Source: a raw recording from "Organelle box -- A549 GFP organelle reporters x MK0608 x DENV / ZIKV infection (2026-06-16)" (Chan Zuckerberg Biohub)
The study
Live A549 human lung adenocarcinoma cells carrying one GFP organelle marker and one mCherry virus reporter are filmed with or without dengue or Zika virus, in MK-0608 (a chemical inhibitor of viral genome replication) or DMSO vehicle.

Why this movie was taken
It is one of 16 fields from well D3 (dengue virus plus 30 µM MK-0608); companion wells are dengue with DMSO and uninfected with either treatment. Top left: GFP-G3BP1, a stress-granule marker, maximum projection that may not span the whole cell depth. Top right: label-free phase, one plane. Bottom left: mCherry pAL40, a dengue infection sensor; from general knowledge, such sensors are anchored in the endoplasmic reticulum and move into the nucleus once cut by the viral protease. Bottom right: merge, GFP green, mCherry magenta. Spinning-disk confocal, 0.353 µm per pixel, fixed contrast, gamma 0.7; the brightest parts can saturate. Only four frames, at 0, 6, 12 and 18 h after the first; filming began a few hours after virus was added, exact delay and dose not given. Cells can move, divide or detach unseen between frames. No correction for bleaching, drift or focus. Fields of one well may overlap and are not independent replicates.

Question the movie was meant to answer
In dengue-exposed cells given MK-0608, do the distributions of G3BP1 and the infection sensor change over 18 h, and in which cells?

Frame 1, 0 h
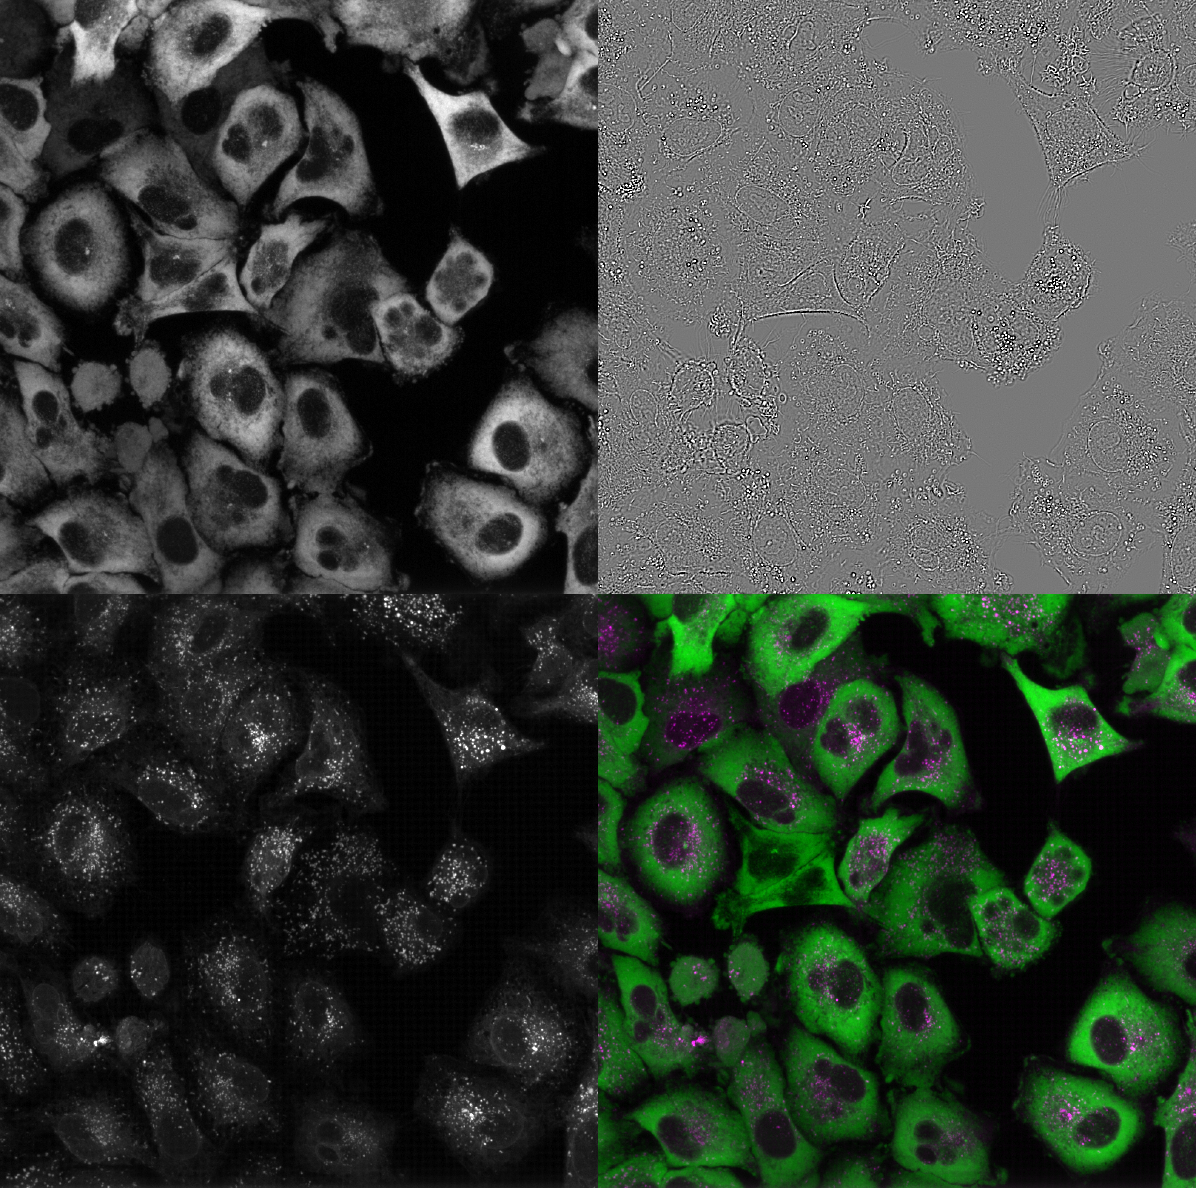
These A549 lung carcinoma cells report two sides of a dengue infection. G3BP1 is an RNA-binding protein that is normally dispersed in the cytoplasm. When translation initiation stalls, it condenses with untranslated mRNA into stress granules. The pAL40 sensor should sit on the endoplasmic reticulum, where dengue translates its polyprotein, until the viral NS2B-NS3 protease frees its mCherry to enter the nucleus. MK-0608, a nucleoside analogue, blocks viral RNA synthesis but not entry or translation of the incoming genome, so the test is whether too little protease accumulates to trip the sensor.

At this start, hours after virus addition, most cells look unstressed: G3BP1 fills the cytoplasm smoothly and spares the nuclei. The few small perinuclear specks also occur in uninfected wells, so they are not a response to virus. Expression varies between cells. The sensor outlines many nuclear envelopes and forms a faint cytoplasmic haze, as expected for ER. Its brightest signal is puncta beside the nuclei, also present without virus; mCherry stays fluorescent in lysosomes (PMC3931630), so these may be sensor delivered there. No nucleus clearly exceeds its cytoplasm. Two G3BP1-poor neighbours have nuclei that stand out in the merge only because GFP is scant. Two adjoining spindly cells carry almost no sensor and cannot report infection. Several cells have lobed or multiple nuclei, and a few small rounded cells without a visible nuclear void may be dying or dividing.

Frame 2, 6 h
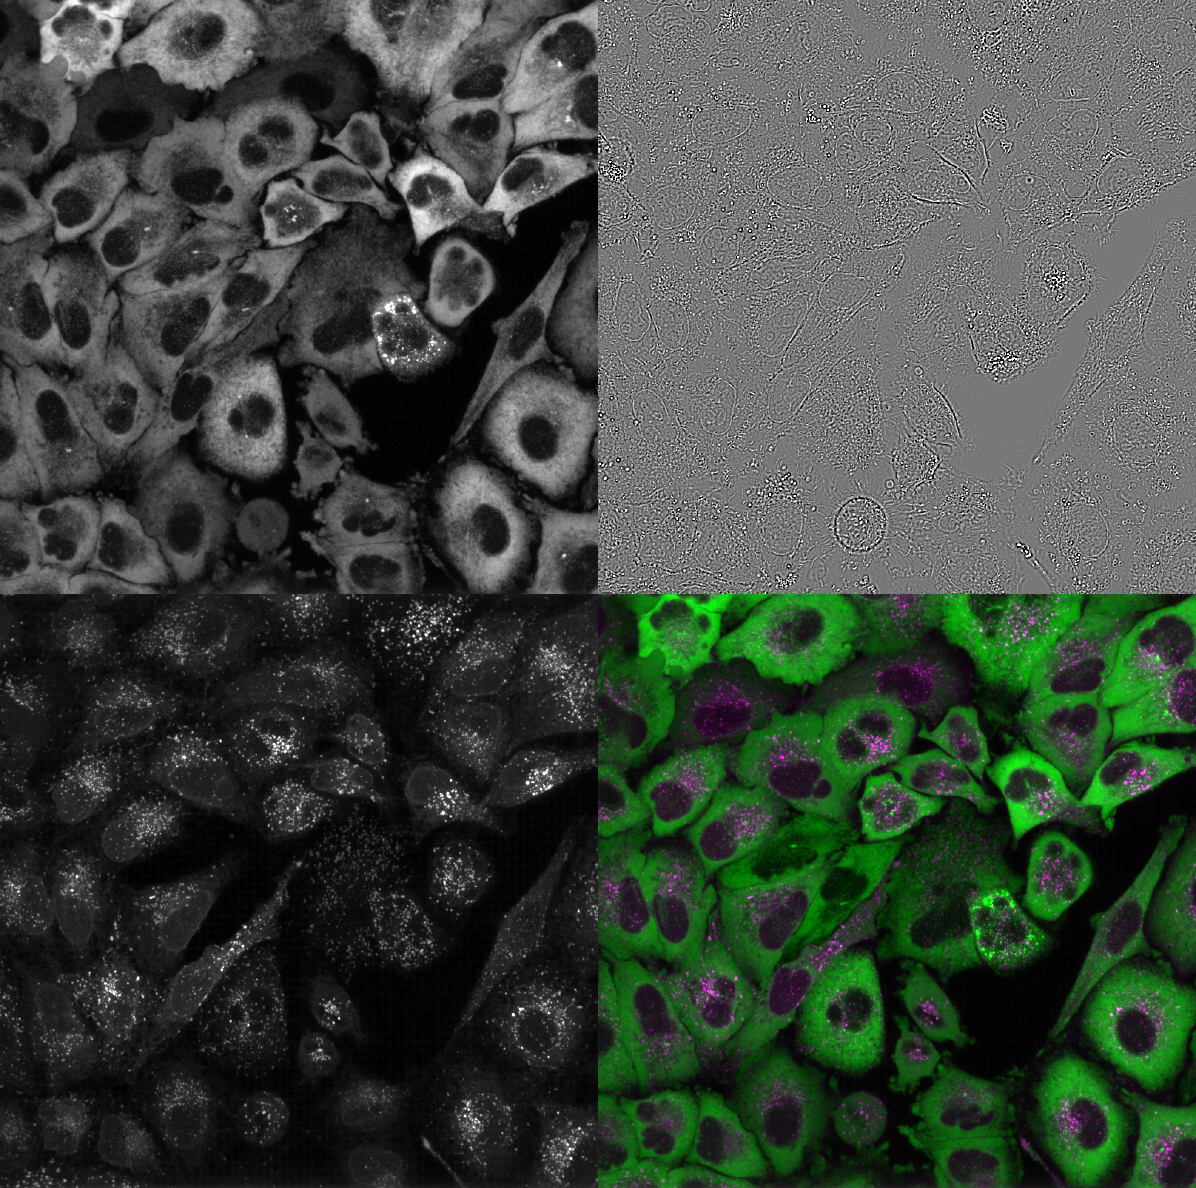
One cell has launched what looks like a strong stress response. The multinucleate cell beside the large, flat, G3BP1-poor cell had mottled G3BP1 at 0 h; now many bright G3BP1 foci crowd its cytoplasm around dark nuclei, consistent with stalled translation condensing mRNA into stress granules. The sensor puncta are largely separate from them, arguing against bleed-through. Its neighbours stay smooth apart from perinuclear specks, clumped in one small cell nearby, of the kind uninfected cells also carry. The drug or medium is therefore not stressing every cell, and none of the uninfected drug-treated cells examined shows such granules. Viral RNA could be the trigger, but so could damage in an abnormal multinucleate cell, and its nuclei show no sensor gain.

Elsewhere, sensor puncta remain perinuclear. One elongated cell has a faintly mCherry-positive nucleus, but its cytoplasm is similarly hazy and its nuclear level lies within the uninfected range, so cleavage remains unproven. In a vehicle-treated dengue field several nuclei have already begun to fill by this time, whereas here essentially none has, as expected if MK-0608 is slowing protease build-up. Cells have spread or moved into much of the gap, cutting the bare area from about 20% to 6% of the field, and one now-rounded cell lacking a nuclear void is probably mitotic.

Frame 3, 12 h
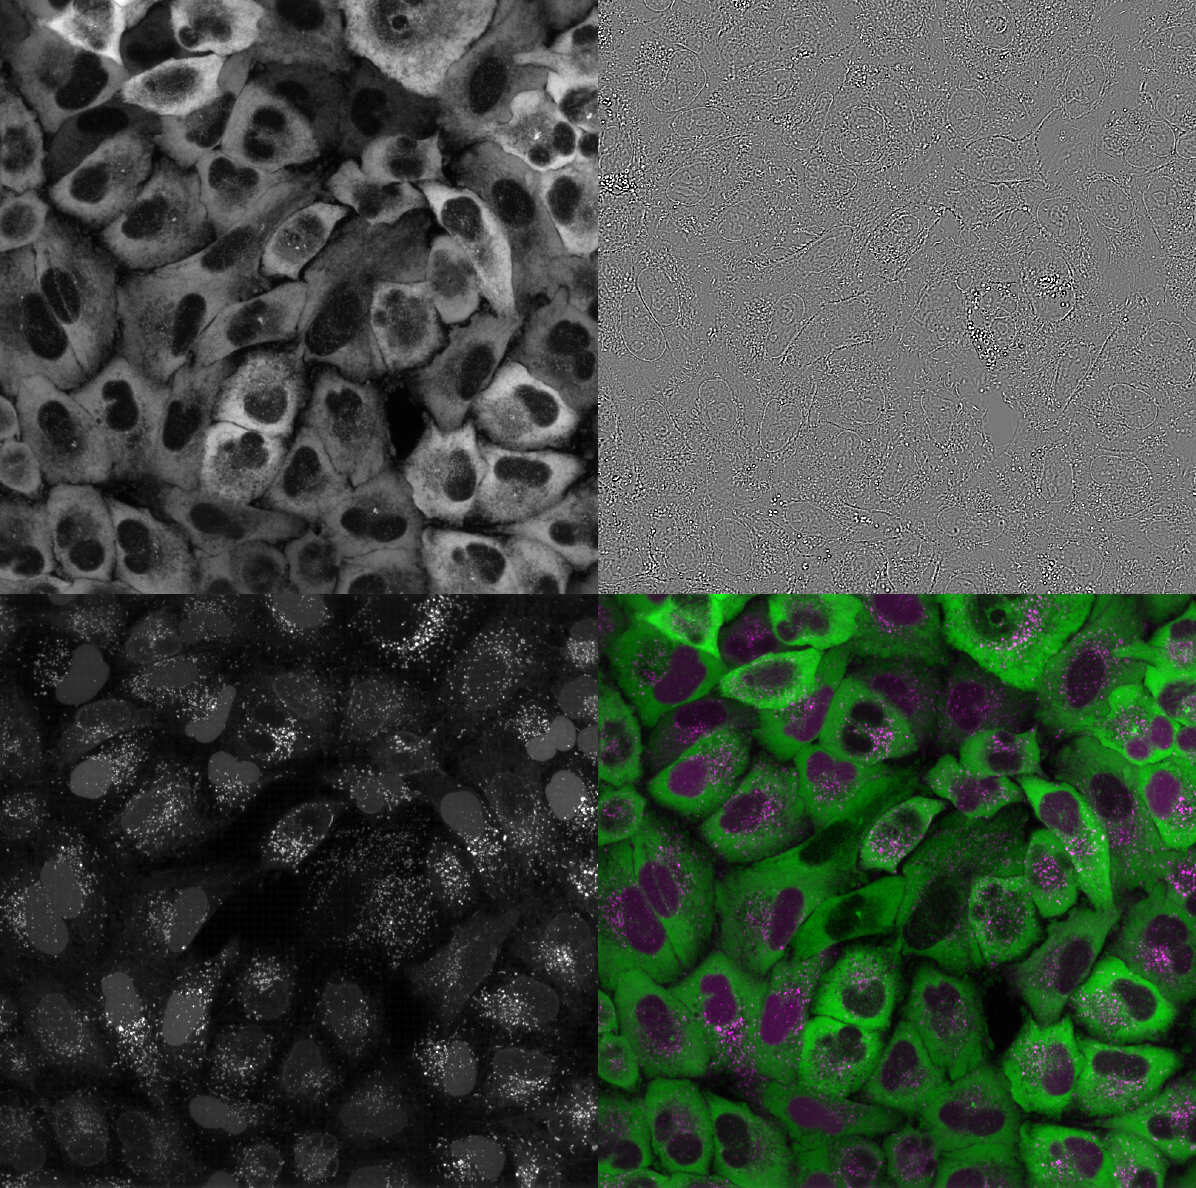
Dengue's protease has probably become active in many cells despite MK-0608. Over a dozen nuclei, nearly all dark at 6 h, now hold smooth mCherry, often above the diffuse cytoplasmic level, as expected if NS2B-NS3 has freed the sensor. Nuclei in uninfected wells, with or without drug, stay dim at the same time, so general leakage of the sensor does not explain the gain. By a strict test, about a quarter of nuclei exceed almost any uninfected nucleus, against about two-thirds in a vehicle-treated dengue field; the drug therefore seems to slow the response without preventing it. An incomplete replication block or translation of incoming genomes could supply the protease. The elongated cell with a hazy nucleus at 6 h seems to be among the brightest now, but that haze was too weak to call early cleavage. Nuclear signal varies widely, perhaps reflecting differences in protease, sensor level or timing. The two sensor-poor spindly cells keep dark nuclei.

Sensor-positive cells keep largely smooth G3BP1, so protease activity need not bring stress granules. The multinucleate cell has lost its large foci, retaining only fine speckling, and its nuclei remain dark: its stress was reversible and not evidently protease-linked. Cells have meanwhile nearly closed the gap.

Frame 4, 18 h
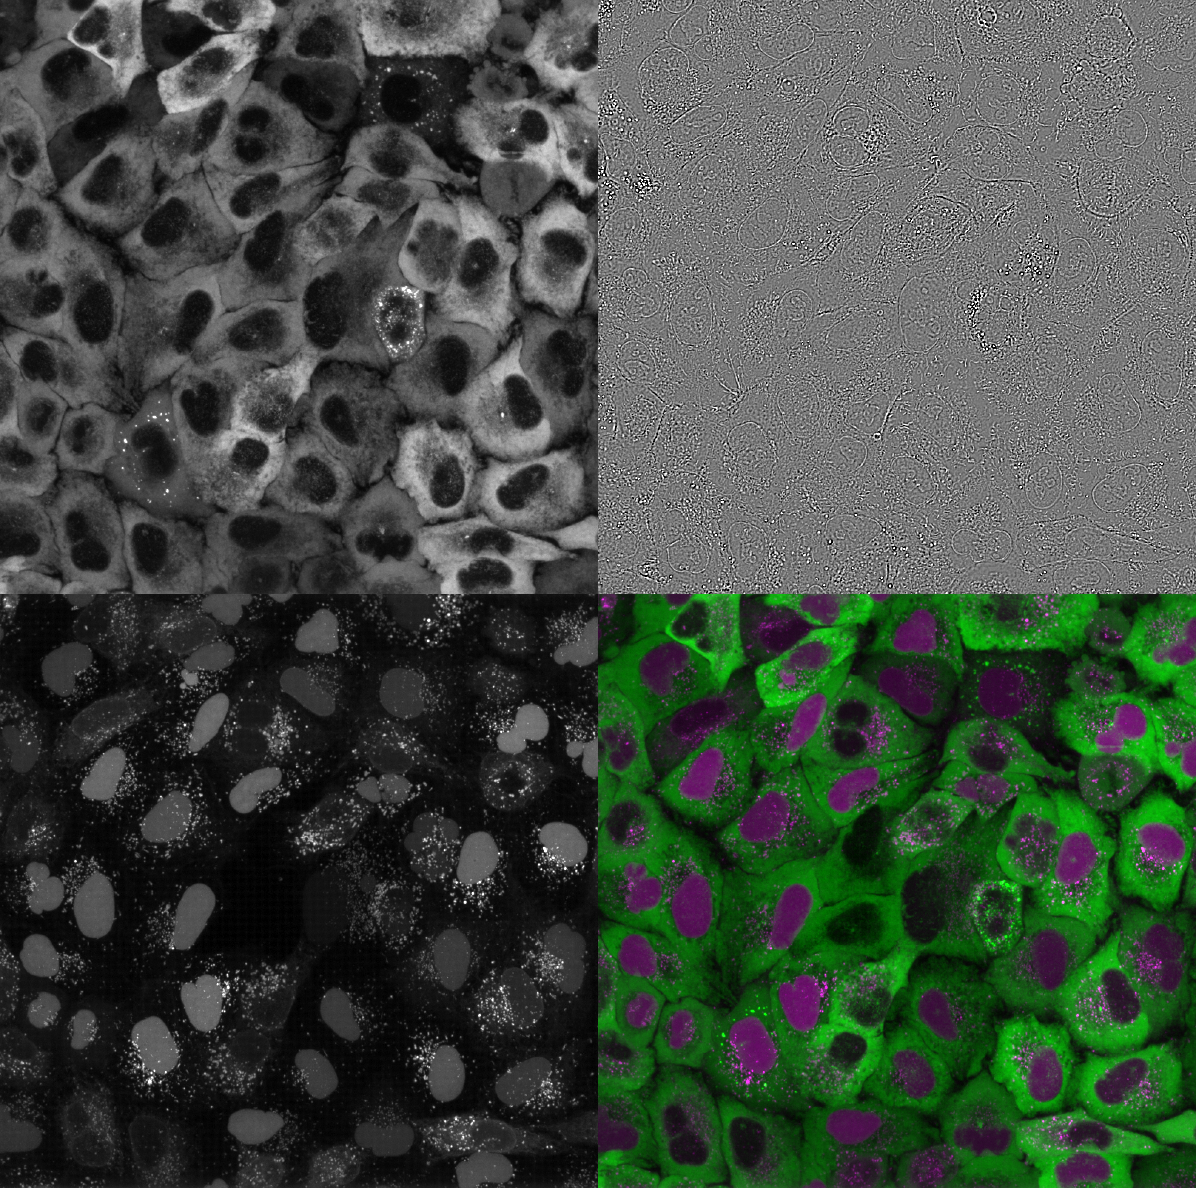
Protease-like release of the sensor has continued: most sensor-expressing nuclei now hold mCherry, many brighter than at 12 h, and about half exceed almost any uninfected nucleus. The diffuse cytoplasmic haze has fallen by over a third since 12 h, as expected if the ER-bound pool is being cut and moved; it does not fade in uninfected wells, arguing against bleaching. Cleaved sensor accumulates, so this needs ongoing protease activity but not rising viral replication. Typical nuclei here remain dimmer than in a vehicle-treated dengue field at 12 h, so MK-0608 seems to delay or dampen the response. The two sensor-poor cells and a few others keep dark nuclei. The large flat cell, also sensor-poor, has a faint nucleus that now exceeds its cytoplasm, reversing its earlier pattern.

Stress granules now also form in at least two sensor-positive cells: one with among the brightest nuclei, and a G3BP1-poor cell with moderate nuclear signal. Similar cells appear in other dengue fields but not in the uninfected ones examined, favouring an infection-linked response. Viral RNA sensed by PKR could stall translation there, but most equally positive neighbours stay smooth; in Huh7 cells dengue induces only sporadic, oscillating granules and suppresses the stress response (PMC5225315). The multinucleate cell has rebuilt dense foci and contracted, so its earlier clearance was only a pause in stress. Its nuclei are at most faintly labelled, leaving a link to infection open. A rounded cell with a faint chromatin-like bar is probably in metaphase, so division continues.

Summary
Dengue translates its polyprotein on the ER, where its NS2B-NS3 protease should cut the pAL40 sensor and let mCherry enter the nucleus. G3BP1 reports a separate response: when translation initiation stalls, it condenses with mRNA into stress granules. At 0 h, G3BP1 was mostly smooth, and the sensor lay in puncta, nuclear envelopes and a faint haze, with no nucleus clearly filled. By 6 h, a multinucleate cell had dense G3BP1 foci, while one elongated cell had a hazy nucleus still within the uninfected range. By 12 h, over a dozen nuclei held smooth mCherry, and the multinucleate cell had lost its large foci. By 18 h, most sensor-expressing nuclei were positive, many more strongly, while cytoplasmic haze had faded, as expected if an ER pool was cut and moved. The multinucleate cell had rebuilt its foci with nuclei at most faintly labelled, and at least two sensor-positive cells had scattered granules. Cells meanwhile spread or moved into the gap, and probable mitotic cells at 6 and 18 h suggest continued division.

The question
Largely answered. The sensor's distribution changes in most cells that express it: nuclei are dark or faint at 0 and 6 h, many are positive at 12 h, and most at 18 h. Two sensor-poor cells and a few others stay dark, the large flat cell gains only a faint nucleus, and the multinucleate cell is uncertain. Nuclei in three uninfected fields, with or without drug, show no such gain over 18 h, so it depends on dengue exposure, and viral protease is its probable cause. Compared with one vehicle-treated dengue field, release here is later and weaker: by a strict test, about a quarter of nuclei are positive at 12 h against two-thirds, and about half at 18 h against two-thirds. MK-0608 thus seems to slow the response, not abolish it, though this compares few fields from one well each. G3BP1 changes in only a few cells: the multinucleate cell (6 and 18 h) and at least two sensor-positive cells (18 h). Most positive cells stay smooth. Viral RNA or NS3 staining is needed to measure infection directly.

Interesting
1. The multinucleate cell's foci appear, clear and return. Cycling stress granules are known for hepatitis C virus, and dengue induces a few sporadically oscillating ones in Huh7 cells (PMC5225315); repeated damage in an abnormal cell is the alternative. Scattered granules occur in the dengue fields examined, with or without drug, but not in the uninfected ones. The foci are clear, but the cause is uncertain and identity across gaps rests on position. Image every few minutes, add ISRIB or a PKR inhibitor, then stain phospho-eIF2α and viral RNA.

2. Many nuclei gain sensor between 6 and 12 h, suggesting one broadly synchronous infection round rather than spread from a few foci; uninfected wells argue against leakage. A similar ER-anchored sensor began moving about 8 h after dengue infection and not in mock cells (PMC9640912). Confidence is moderate, since 6 h sampling hides the order. Image faster, block re-entry with neutralising antibody, and compare a non-cleavable sensor.

3. Bright perinuclear puncta persist in cells whose nuclei fill, so some sensor seems unavailable for release. They are equally present without virus, so infection does not create them. Lysosomal mCherry that resists acid (PMC3931630) is a likely but unproven explanation. Test with LAMP1 or LysoTracker colocalisation and by blocking lysosomal or ER-phagy delivery.

